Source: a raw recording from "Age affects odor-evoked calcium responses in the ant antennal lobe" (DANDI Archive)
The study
The authors image the antennal lobe of living clonal raider ants (Ooceraea biroi) during odour stimulation, asking whether odour coding differs between young, nurse-like ants (about two weeks) and older, forager-like ants (about two months). Five general odorants, two alarm pheromones and paraffin oil solvent were used, with odours at 3% or 48%.

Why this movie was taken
It is one of many recordings made to compare ages and odours, and was not chosen for what it shows. A 60-day-old female worker (clonal line B; ie1-DsRed, ObirOrco-QF2, 15xQUAS-GCaMP6s) receives 48% ethanol, triggered from 2.4 to 7.4 s. GCaMP6s reports calcium in Orco-positive olfactory sensory axons in the glomeruli. Right antennal lobe, two-photon; up is lateral, right anterior (the picture may be rotated or mirrored). Top row: mean of 4 planes 25-70 µm deep; bottom: 85-130 µm. Left: fluorescence, contrast fixed per row. Right: dF/F against the first 3 volumes (dark grey no change, brighter a rise, black a fall). 40 volumes, 1.21 s apart, 0-47.18 s; 0.385 µm per pixel. Only 8 of 33 planes are used, so some glomeruli are missed. Aligned in x and y only: depth shifts can cause flicker or lobe-wide mottling; bleaching is uncorrected.

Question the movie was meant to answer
Does calcium in the antennal lobe change around the ethanol stimulus in this older ant, and if so where, when and in which direction?

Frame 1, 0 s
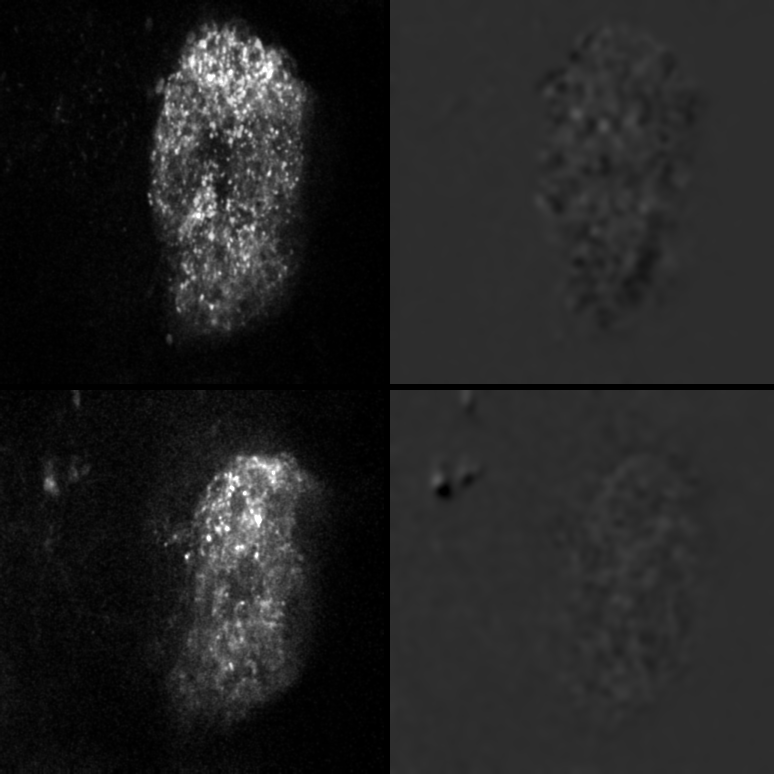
The antennal lobe is the first odour-processing centre in the ant brain, and here it is seen through its input axons alone. Olfactory sensory neurons in the antenna use odorant receptors paired with the co-receptor Orco, which together form cation channels. In insects generally, axons sharing a receptor converge on one glomerulus, so an odour is represented by which glomeruli are active. Spikes reaching the terminals open calcium channels, driving transmitter release onto projection neurons and local interneurons. GCaMP6s reports that calcium; local inhibition can also lower it. The ethanol pulse will test which of these inputs an old, forager-age worker recruits.

The lobe is now at rest, 2.4 s before the stimulus trigger. GCaMP6s already fills it with a fine punctate texture, probably axon branches and terminals, most densely at the lateral end. Brightness here reflects expression, axon density and depth as well as resting calcium, so bright regions need not be more active. The dF/F shows only weak speckle, stronger in the superficial planes, with a slightly darker strip along their anterior-medial edge. Because this volume is part of its own baseline, these differences are probably noise, slight movement or minor spontaneous fluctuation. No glomerulus stands out as active.

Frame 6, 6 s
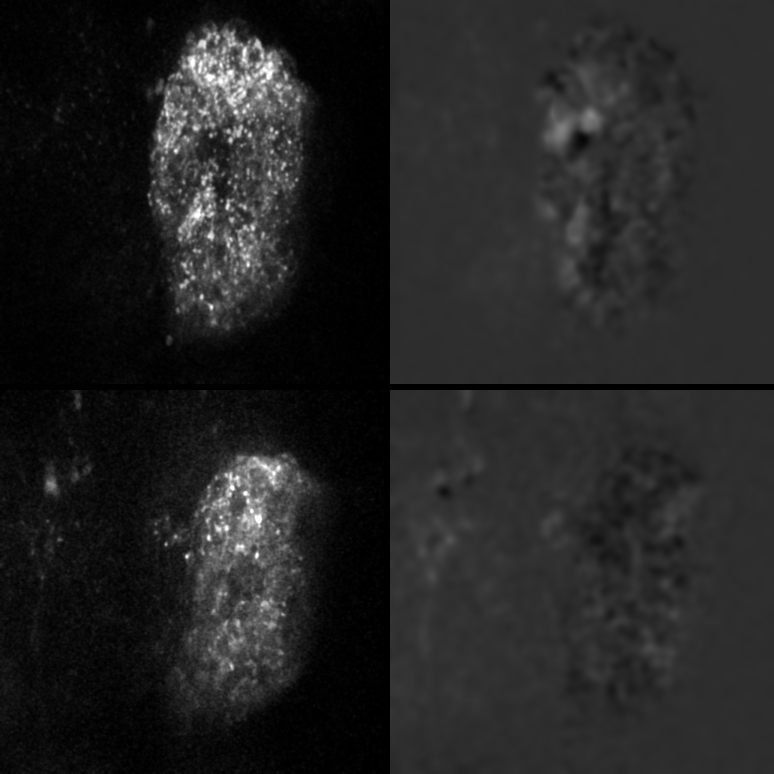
Ethanol is now probably driving a small, spatially restricted set of olfactory sensory inputs. In the superficial planes, axons at the posterior edge of the lateral half raise their calcium in two adjoining patches. The rise is absent at about 4 s, reaches about 25% at 5 s and 40% by 6 s. Weaker rises of roughly 15-20% appear at the lateral end and farther medially along the posterior edge. Their persistence and growth set them apart from the earlier speckle. The lag of roughly 1-2.5 s after the trigger probably combines odour delivery, spike-driven calcium entry and GCaMP6s's slow rise, sampled only every 1.21 s.

Fine labelled fibres behind the lobe, already faintly visible at rest, also brighten in place from about 4 s. They may be other labelled neurites responding to the odour or its air flow; their identity is unknown.

A compact dip sits between the two strongest patches. It could reflect an input losing its resting activity, through receptor inhibition or presynaptic inhibition by local interneurons, but tissue shift is also possible. The deep axons show only diffuse, slightly darker mottling, with no clear glomerular response, so broad inhibition cannot be inferred.

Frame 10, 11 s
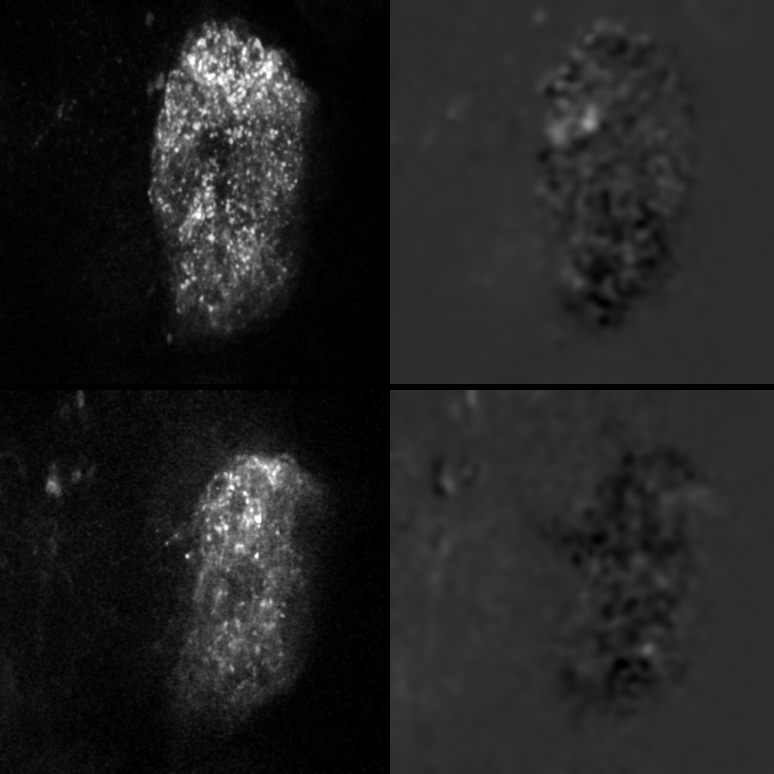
The two strongly excited olfactory inputs hold their calcium rise past the end of the ethanol trigger at 7.4 s, then begin to recover. Both stay near 45-50% through 8-10 s. By 11 s the one nearer the posterior edge has dropped to about 30%, while the inner one has barely changed. Lingering ethanol, continued firing, calcium extrusion and slow GCaMP6s unbinding could all contribute to this tail. The weaker lateral and medial rises last through about 8 s and have largely faded, so these inputs recover sooner.

The dip between the pair shrinks from 8 s and is nearly gone by 10 s, before its neighbours recover. That timing fits a suppressed input regaining its resting activity as the odour clears, but a shift of tissue could also produce it.

From 10 s, the superficial medial lobe darkens in coarse speckle and the deep planes become more mottled, while a bright structure outside the deep lobe turns into a dark-bright pair. A depth shift, perhaps with bleaching, explains this better than widespread inhibition. The fibres behind the lobe brightened in place much earlier and are now fading, so they behave more like an odour-time signal than like tissue drifting into view. One small spot in the medial deep lobe stands about 20% above baseline at 8-11 s. Ethanol could be driving it, but it grows together with the mottling, so it is not convincing.

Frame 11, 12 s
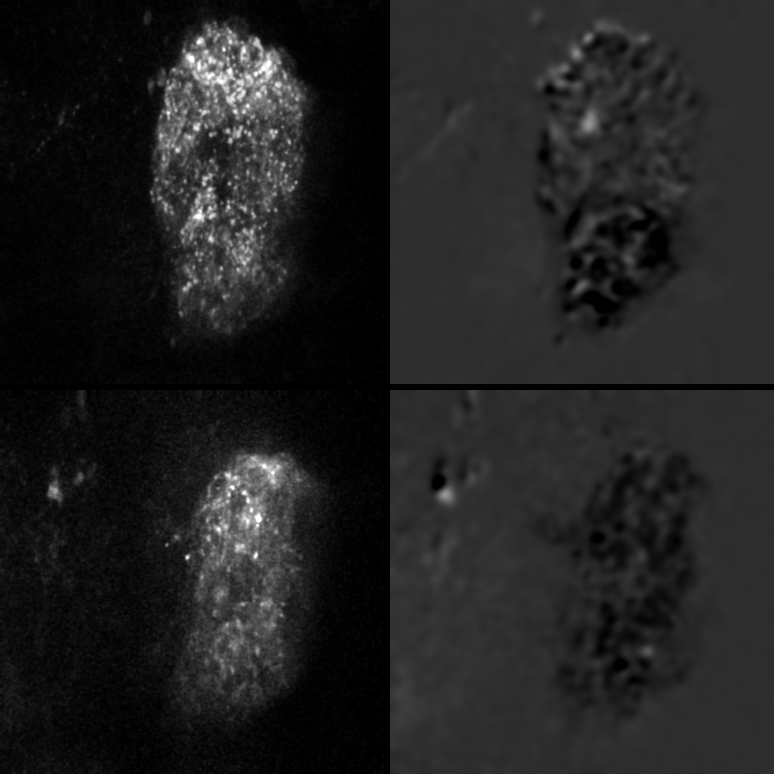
The ethanol-driven input is now shutting down at different rates in its two patches. Calcium in the axons nearest the posterior edge has fallen to about a quarter of its peak, while the adjoining inner patch still holds about 40%, slightly smaller than at 11 s. The two may be separate glomeruli whose receptors release ethanol, or whose axons stop firing, at different speeds. A slight tissue shift could exaggerate the difference, but not a stronger peak in the inner one, since both reached similar levels.

The superficial medial lobe darkens abruptly, but this is probably not inhibition of its axons. The loss is a mosaic of dark holes and pale streaks, with a nearly straight border across the lobe that looks unlike glomerular outlines. In the deep planes, a bright structure outside the lobe has become a dark-bright pair, a sign of displacement. The brain probably moved, perhaps partway through a scan. The deep axons remain diffusely darker, with no clear odour response.

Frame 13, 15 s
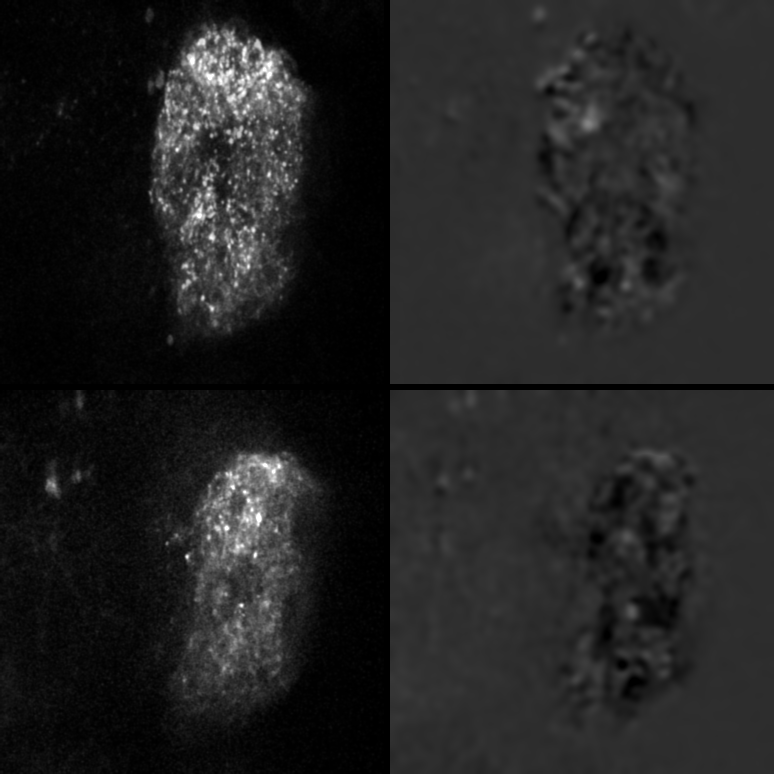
The inner ethanol-driven input still holds raised calcium more than 7 s after the trigger ended, so its recovery is slow. Its patch stays compact at 13 and 15 s and declines only gently, to about a third above baseline. Axons between it and the posterior edge recover slightly to a little under 20%, so part of their fall at 12 s was probably movement. They still remain at about half the level of the inner patch after the tissue has realigned, which supports two inputs that recover at different rates. Lingering ethanol or prolonged firing could sustain this signal; GCaMP6s unbinding alone is probably too fast.

The superficial medial axons regain most of their signal within one volume, by 13 s, while the displaced structure outside the deep lobe realigns by 15 s. This abrupt recovery supports brain movement over inhibition. Two dark spots remain medially and could be suppressed inputs, but incomplete return to the original depth is likelier. The deep axons show patchier dark and light mottling, with no convincing odour response.

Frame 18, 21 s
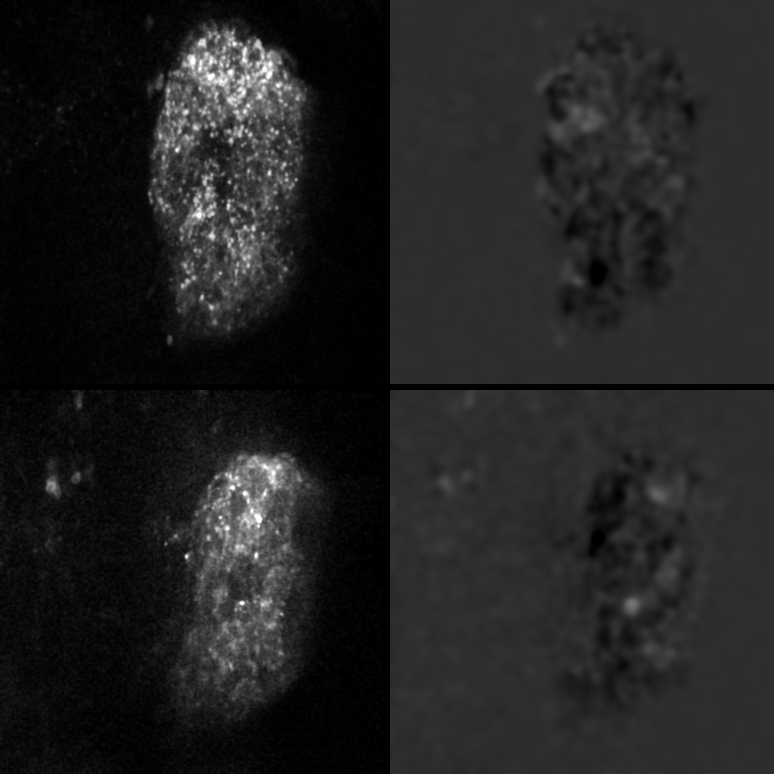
The inner ethanol-driven input is still slowly winding down more than 13 s after the trigger ended. Calcium in its axons remains about 20% above baseline at 21 s, but the patch is dimmer and more diffuse than at 15 s. Residual odour or prolonged firing remains plausible, though a lasting depth offset could contribute.

In the deep planes, a small mid-lobe spot, already faint at 15 s, strengthens by 19 s and holds, and another emerges near the lateral-anterior edge at 19-21 s. Late or spontaneous activity in these axons is possible, but bright puncta drifting into the imaged planes are at least as likely: the structure outside the lobe flips from bright to dark by 18 s and back by 21 s, so depth is still changing. The dark strip along the posterior edge fits the same cause.

One of the two medial superficial dips persists and widens. It began to form at about 10 s, as the medial lobe first darkened in coarse speckle, and it already sat near the lower limit of the contrast by 15 s. Gradual loss of tissue overlap, perhaps with bleaching, remains likelier than sustained inhibition.

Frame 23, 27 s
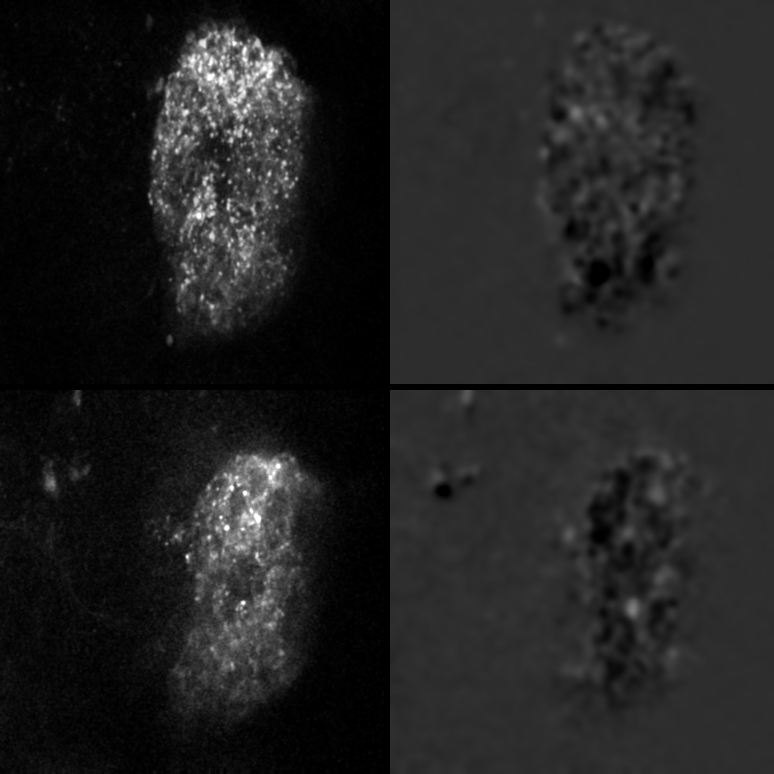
The last clear trace of the ethanol response is now merging into the background, so the excited olfactory axons have nearly returned to resting calcium about 20 s after the trigger ended. The inner superficial patch fades through 22-25 s and by 27 s has broken into speckle hardly stronger than its surroundings.

In the deep planes, the lateral-anterior spot peaks near 22 s and then declines, while the mid-lobe spot holds steady. The structure outside the lobe meanwhile flips from bright to dark and back, ending dark, so the brain is still shifting, perhaps with pumping or muscle movement. Neither spot follows these flips, which slightly weakens my suggestion that drifting puncta explain them. Late or spontaneous calcium activity remains possible, but slow drift could still produce both, and their delay makes a direct ethanol response unlikely.

The medial superficial dip also persists through the flips. That fits a lasting depth offset or local bleaching; sustained inhibition cannot be excluded, but nothing ties it to the odour.

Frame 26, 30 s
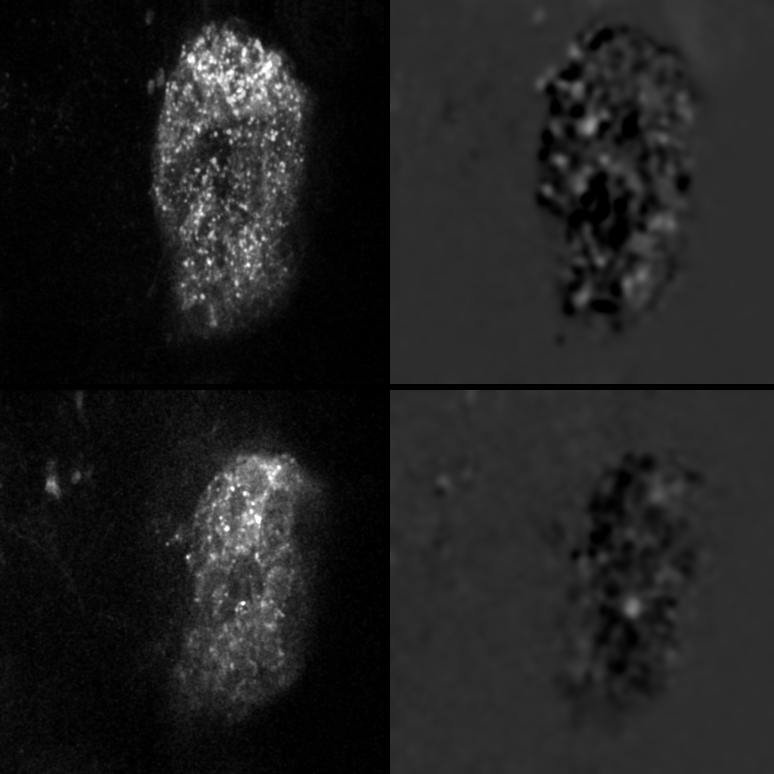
The olfactory axons show no new calcium response that can be trusted here; the brain has probably moved again. Superficial axons were almost uniformly near or slightly below baseline at 28-29 s, with the ethanol-driven inner patch reduced to a faint spot. By 30 s, within one volume, they break into a mosaic of sharp dark holes and bright specks while the fluorescent puncta rearrange, most strongly through the middle of the lobe rather than at its medial end as at 12 s. Tissue shifting fits this better than many inputs being inhibited together. A bright speck near the former inner patch is part of this mosaic, so it is not evidence of renewed ethanol drive.

The long-lasting medial dip holds through 29 s, then breaks up as the tissue shifts. Displacement would break up any local feature, so this does not separate a depth offset from bleaching or suppression.

The deep axons barely change, mottled and mostly slightly dark, so this movement hardly reached them. Their mid-lobe spot holds, but without a real disturbance of its layer that says little about whether it is late activity, and nothing links it to ethanol.

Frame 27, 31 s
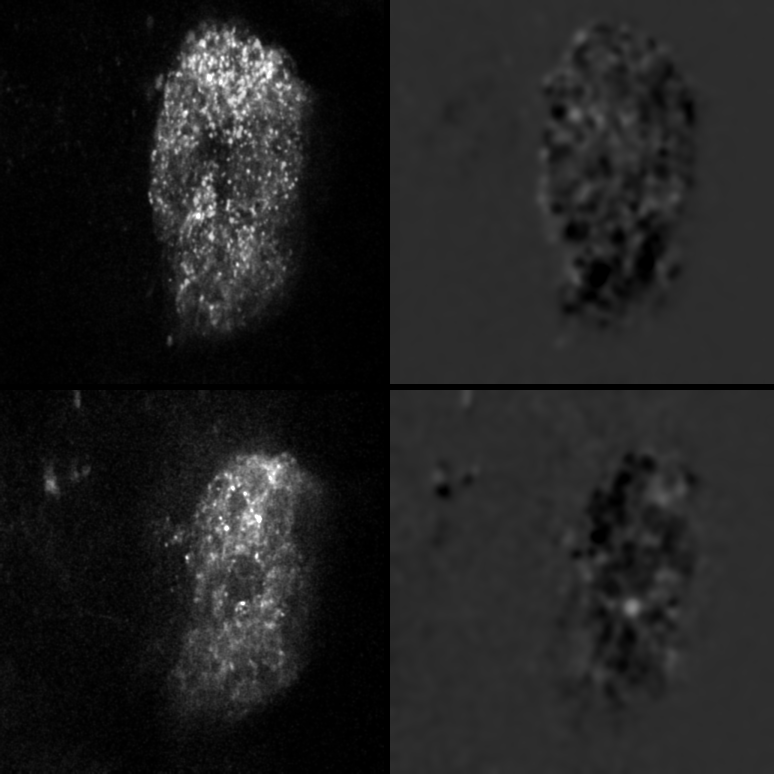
The olfactory axons are back near resting calcium across most of the superficial lobe. The dark-and-bright mosaic of 30 s collapsed within one volume, a recovery like that after the 12 s disturbance. Lifting real inhibition would be unlikely to restore so many inputs together while the puncta also rearrange, so the brain has probably settled back towards its earlier position. Near the ethanol-driven inner input only a small, faint spot remains, no stronger than the surrounding speckle, so there is no sign of renewed drive.

Two dark patches stand out medially again, much as after the first movement. Bleaching or suppression could leave such a lasting local mark, though incomplete realignment in depth still seems likeliest.

In the deep planes, the mid-lobe and lateral-anterior spots both hold nearly steady even as the structure outside the lobe turns dark. Neither follows that displacement closely, so modest late activity remains possible in both, but slow drift could also have brought brighter puncta into these planes.

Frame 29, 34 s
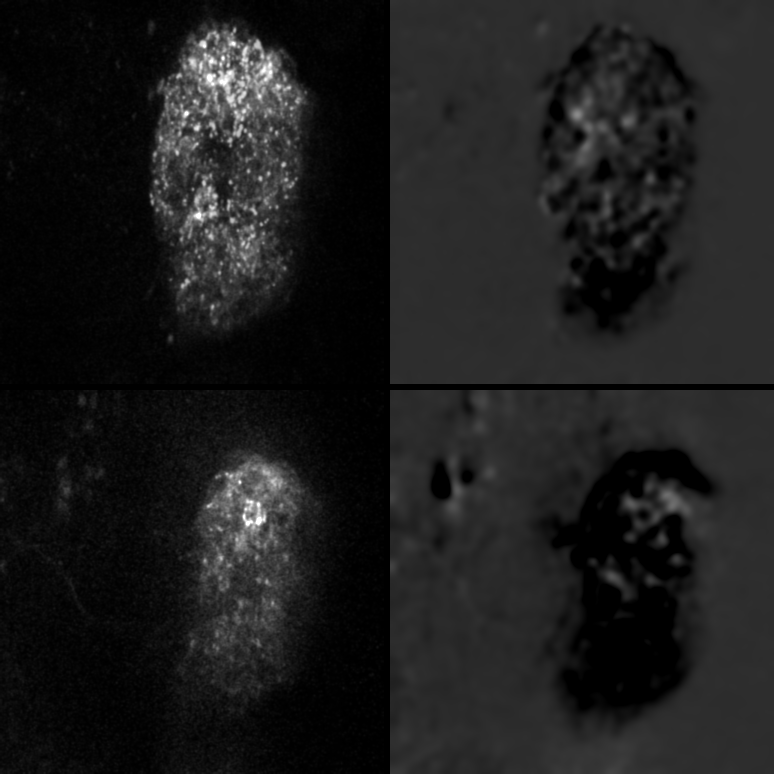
The deep axons appear to go dark together, but the lobe has almost certainly moved out of the imaged depths rather than being inhibited. They were little changed at 33 s, then at 34 s nearly all fall far below baseline within one volume. Inhibition should dim the same axons in place. Instead, the lobe's cross-section narrows and its puncta are replaced by a new pattern that includes a small bright ring, while the bright structure outside shifts and a thin fibre behind the lobe changes its course. The few bright patches left are probably newly exposed tissue. The mid-lobe spot is lost with this change, so its disappearance says nothing about whether late activity there ended.

The superficial axons are less disturbed, perhaps because the movement came partway through the scan or affected depths unequally. Their medial end darkens further, which fits the same displacement. Near the former ethanol-driven inputs, a faint rise at 33 s sharpens into a small spot by 34 s. Spontaneous activity is possible, but its appearance alongside the movement makes a depth shift likelier than renewed ethanol drive.

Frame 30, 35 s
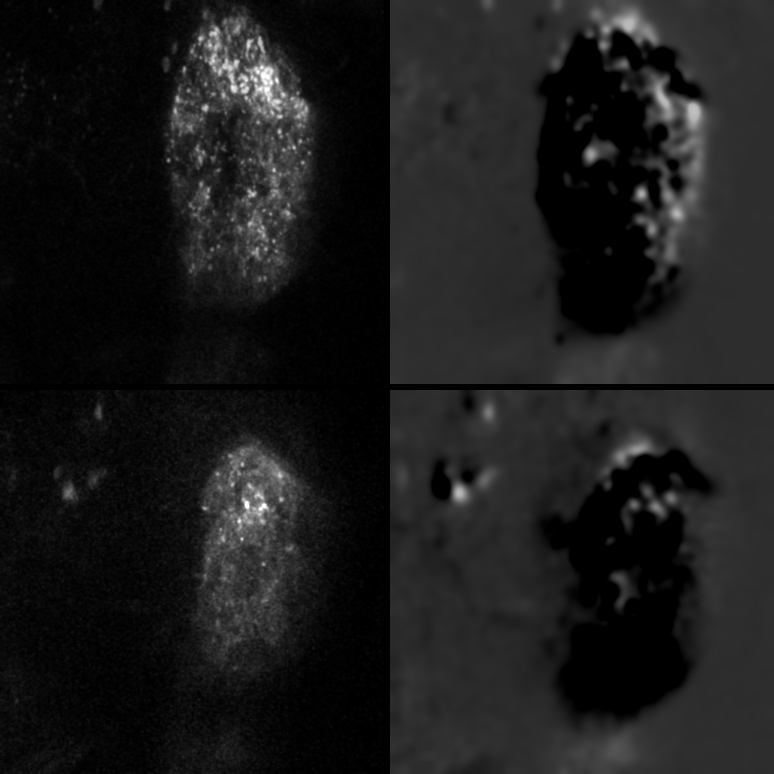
The whole antennal lobe has now been displaced, so calcium in the olfactory axons can't be read from this volume. In the superficial planes, the lobe's outline shifts anteriorly and laterally and its medial end retreats. The dF/F matches that shift, with deep loss along the vacated posterior and medial sides and gain along the anterior and lateral edges. Inhibition would not produce such paired edges or move the outline.

Small ring-like profiles also appear at the lateral end, resembling the ring exposed in the deep planes at 34 s, which has now broken into a cluster of puncta. Deeper tissue has probably risen into the shallower planes, with axons wrapping unlabelled structures, though the rings may be unrelated. The superficial layer now being as disturbed as the deep one fits a movement that began partway through the previous scan.

One bright spot remains near the former ethanol-driven inputs, but amid this displacement it is not evidence of renewed drive. The deep axons remain out of register.

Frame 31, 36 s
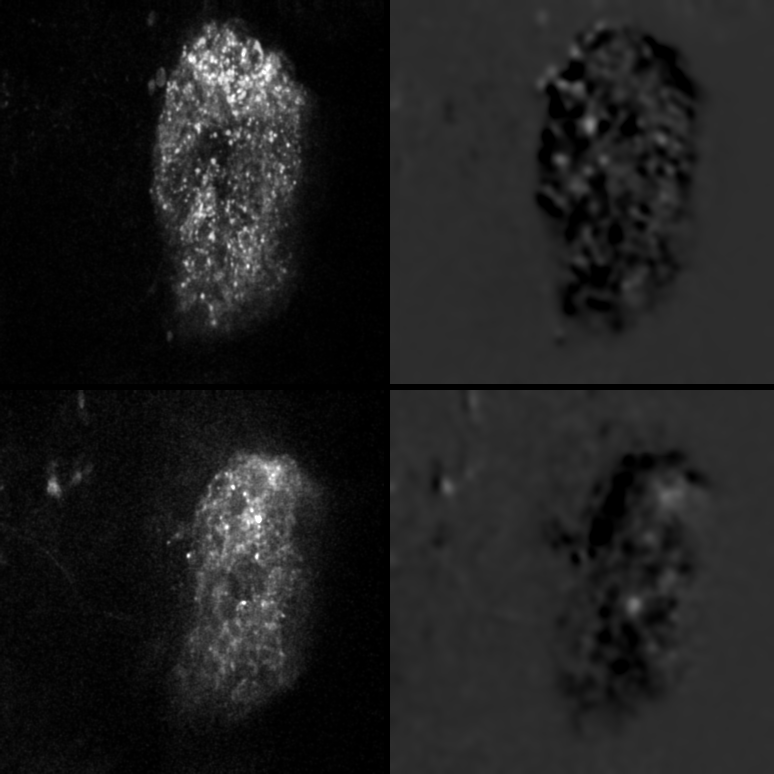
The olfactory axons were not silenced at 34-35 s: the brain has now moved most of the way back, and their signal returns with it. In both layers the lobe regains its length and medial end within one volume, and the near-total loss in dF/F shrinks to scattered specks. Recovery this fast, together with the returning outline, fits displacement far better than release from inhibition.

Realignment is incomplete. Superficial axons keep a mosaic of dark holes, densest posteriorly, with a few bright specks near the former ethanol-driven inputs that are too scattered to suggest renewed drive. A ring-like profile remains at the lateral-anterior end, so either some depth offset persists or the ring belongs to this layer, which weakens my reading of risen deep tissue.

In the deep planes, a dark posterior-lateral strip and a diffuse lateral-anterior gain also fit residual offset. The mid-lobe spot reappears over discrete bright puncta. Modest late activity there remains possible, but shifting puncta explain it equally well.

